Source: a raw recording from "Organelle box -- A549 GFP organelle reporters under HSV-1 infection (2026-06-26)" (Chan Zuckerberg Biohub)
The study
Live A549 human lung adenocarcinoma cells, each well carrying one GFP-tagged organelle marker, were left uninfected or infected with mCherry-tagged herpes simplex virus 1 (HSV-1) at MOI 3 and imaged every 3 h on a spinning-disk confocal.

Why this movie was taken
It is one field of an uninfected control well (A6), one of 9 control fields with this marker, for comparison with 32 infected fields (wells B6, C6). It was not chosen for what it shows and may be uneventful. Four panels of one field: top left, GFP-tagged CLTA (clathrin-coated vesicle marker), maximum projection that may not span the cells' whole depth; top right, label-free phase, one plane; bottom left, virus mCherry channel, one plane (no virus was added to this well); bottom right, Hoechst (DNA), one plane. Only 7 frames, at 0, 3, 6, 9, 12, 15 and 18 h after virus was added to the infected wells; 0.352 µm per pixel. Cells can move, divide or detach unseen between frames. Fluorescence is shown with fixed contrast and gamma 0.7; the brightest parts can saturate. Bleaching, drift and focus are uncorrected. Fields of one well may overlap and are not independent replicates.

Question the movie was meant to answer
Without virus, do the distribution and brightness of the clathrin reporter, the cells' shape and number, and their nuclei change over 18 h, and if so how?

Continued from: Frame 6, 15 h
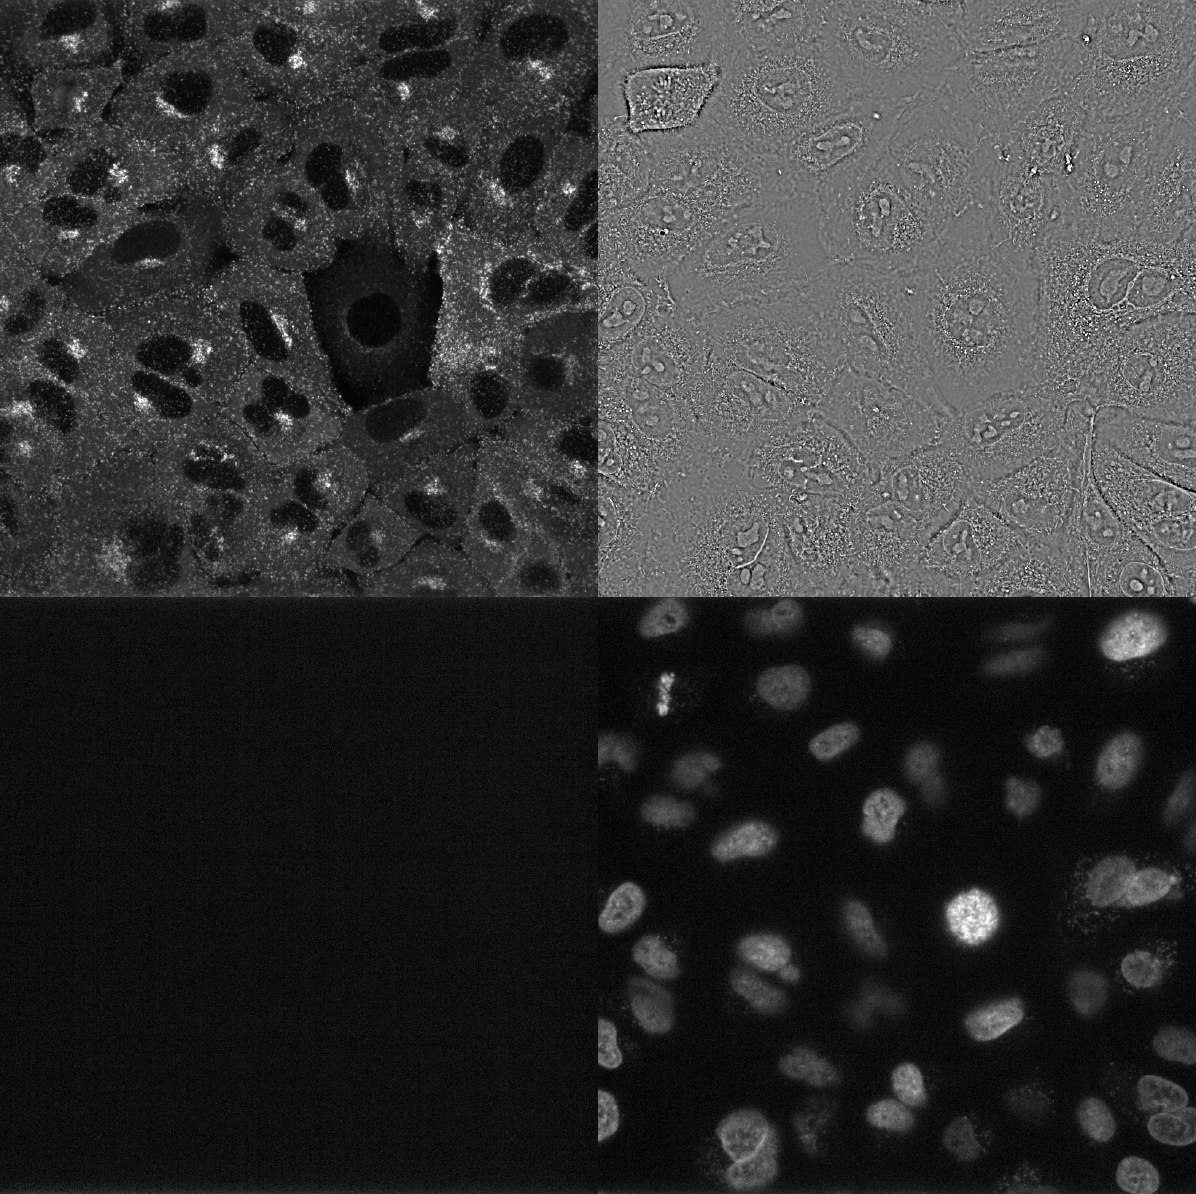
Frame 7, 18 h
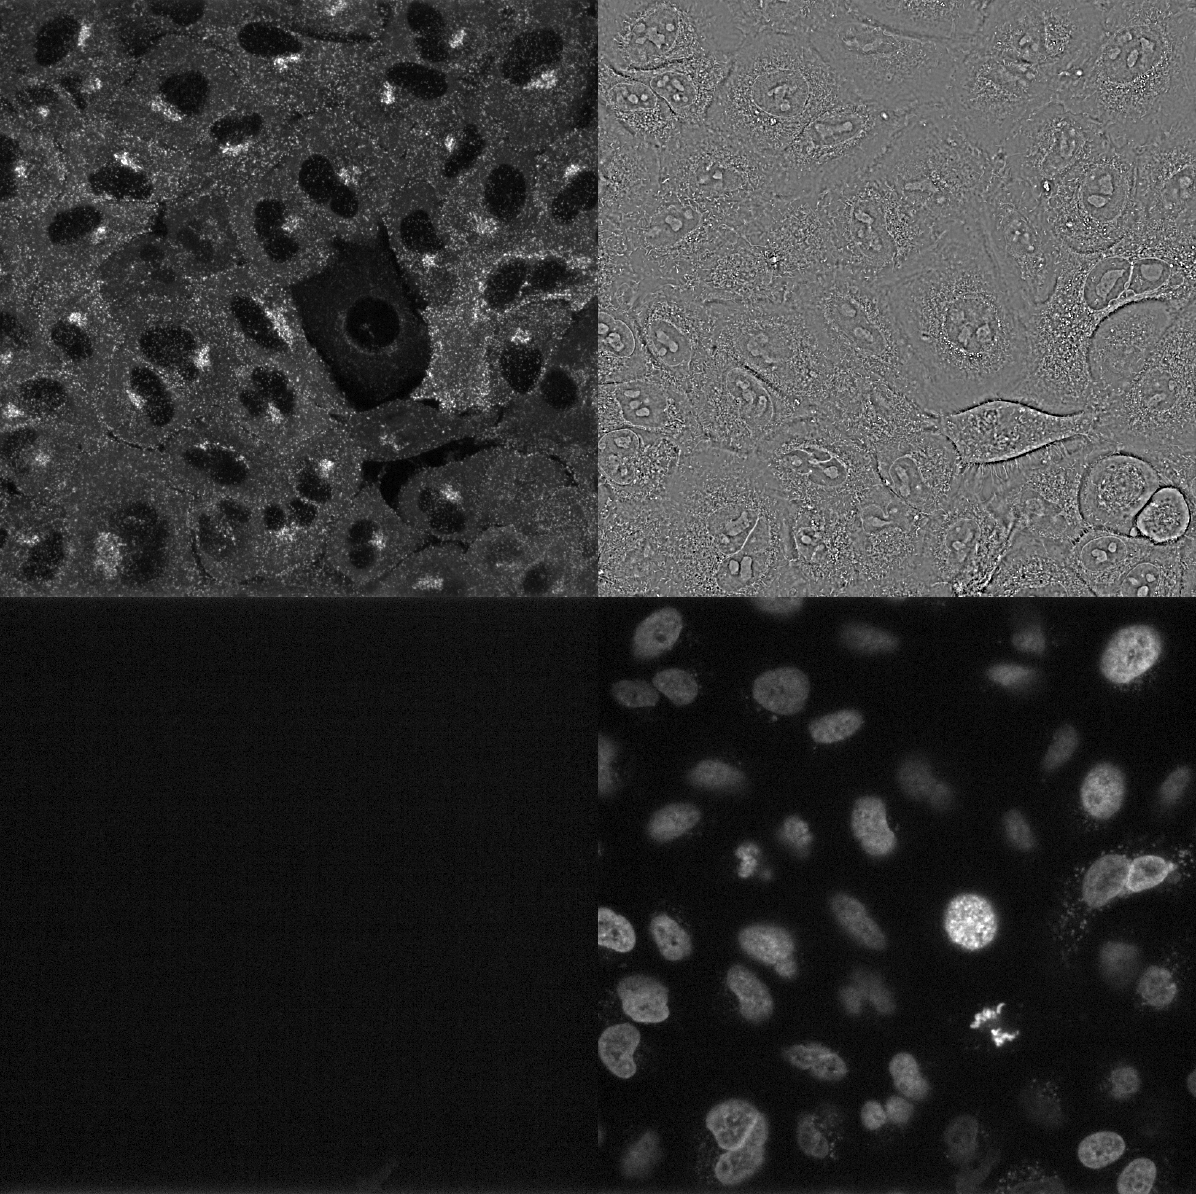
The uninfected sheet is still dividing at 18 h. The metaphase cell near the upper left has become two apposed cells with small, smooth nuclei and small CLTA clusters, so it completed division and began rebuilding nucleus-side coats within 3 h. The weakly labelled cell left of centre now holds two small, clumpy nuclei and a smaller satellite body amid faint, diffuse CLTA, probably late telophase before the Golgi regathers, with some chromatin perhaps left outside. The cell below the CLTA-dark neighbour has contracted to a refractile spindle with retraction fibres, leaving a gap. Its condensed chromosomes form two jagged masses of nearly equal Hoechst signal, about 9 µm apart, which favours early anaphase with ragged plates; a prometaphase ring seen in one plane is not excluded.

One nucleus born before 15 h near the bottom now appears as two small bodies, more likely lobing or fragmentation than another division. Rounded profiles at the lower right could be overlapping cells or blebs; their fate is unclear.

The brightest nucleus never divided. Mitotic cells redistribute CLTA transiently, but interphase cells keep nucleus-side clusters and scattered puncta throughout, with no lasting sheet-wide change in brightness and no cellular mCherry signal.

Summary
These uninfected A549 cells recycle membrane while they proliferate and close a gap. CLTA marks punctate coats, nucleus-side clusters (probably trans-Golgi and endosomal coats) and a diffuse cytosolic pool. At 0 h the cells bordered a large bare area. By 3 h an edge cell had divided and spreading neighbours, with the binucleate cell's broad sheet, had covered roughly 70% of the bare substrate seen in phase. By 6 h only a wedge was left, and by 9 h phase showed none. The binucleate cell retracted its CLTA-rich front by 9 to 12 h and spread again by 15 h, while weakly labelled neighbours held the space.

Division continued throughout. At 9 h two prophase-like nuclei carried loose CLTA arcs and spots instead of compact clusters. At 15 h a metaphase cell held mostly diffuse CLTA with one compact cluster, and by 18 h its two daughters had small clusters. This sequence fits clathrin following the Golgi as it disperses in mitosis and regathers afterwards. At 18 h another cell had contracted with condensed chromosomes in two masses, reopening a small gap. Interphase cells kept their clusters and puncta.

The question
Without virus, interphase CLTA distribution stays essentially stable (compare 0, 6 and 18 h). Median CLTA signal over the covered area stays within about 10% of its 0 h value, though single cells dim or brighten; two other fields of this well rise by about 20 to 30% as they fill. The brightest clusters take a slightly smaller share of the covered area after 0 h (about 3.5% to 2.5% by 6 h, then steady), which focus or cell flattening could explain. Cells become more crowded and confluent: nuclear profiles rise from roughly the mid-thirties to about fifty, although migration and focus make this approximate. Shape changes mainly through spreading and mitotic rounding. Most nuclei remain smooth interphase ovals, alongside persistent lobed or paired ones. Their median Hoechst signal in the imaged plane falls by roughly a quarter from 0 to 18 h; bleaching, dye supply, focus and smaller daughters cannot be separated. No cellular mCherry appears.

The movie answers distribution, shape and proliferation clearly, but brightness and exact counts only partly: there is one field, little tracking between frames, one Hoechst plane and no bleaching correction.

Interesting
The weakly labelled cell with the brightest nucleus never divided. Its nuclear profile grew from about 225 µm² at 6 h to about 275 µm² at 18 h, when it looked round and coarsely speckled, with a faint perinuclear CLTA ring but visible nucleoli. It could be polyploid, held in G2 or nearing prophase. I am confident it did not divide, but not of the cause. Calibrated DNA content, FUCCI and cyclin B1 imaging would test this.

The binucleate cell persisted undivided for 18 h while Hoechst-positive specks became conspicuous around its nuclei. Failed cytokinesis followed by arrest is possible; the specks could be micronuclei, mitochondrial DNA or dye in lysosomes. Confidence is moderate for persistence, low for identity. Lamin, TFAM and LAMP1 labelling, with p53/p21 staining, would help.

Some divisions and nuclei look irregular: three specked nuclei at 6 h where one fragmented nucleus had been, a satellite body beside two new nuclei at 18 h, ragged chromosome masses at 18 h, and a nucleus born before 15 h that then appeared as two bodies. Segregation errors could be intrinsic to A549 or promoted by Hoechst illumination; Hoechst dyes are reported to be phototoxic in time-lapse imaging (discussed in PMC10509460). Confidence is low. Imaging every few minutes with H2B, with and without Hoechst and its excitation light, would separate these.

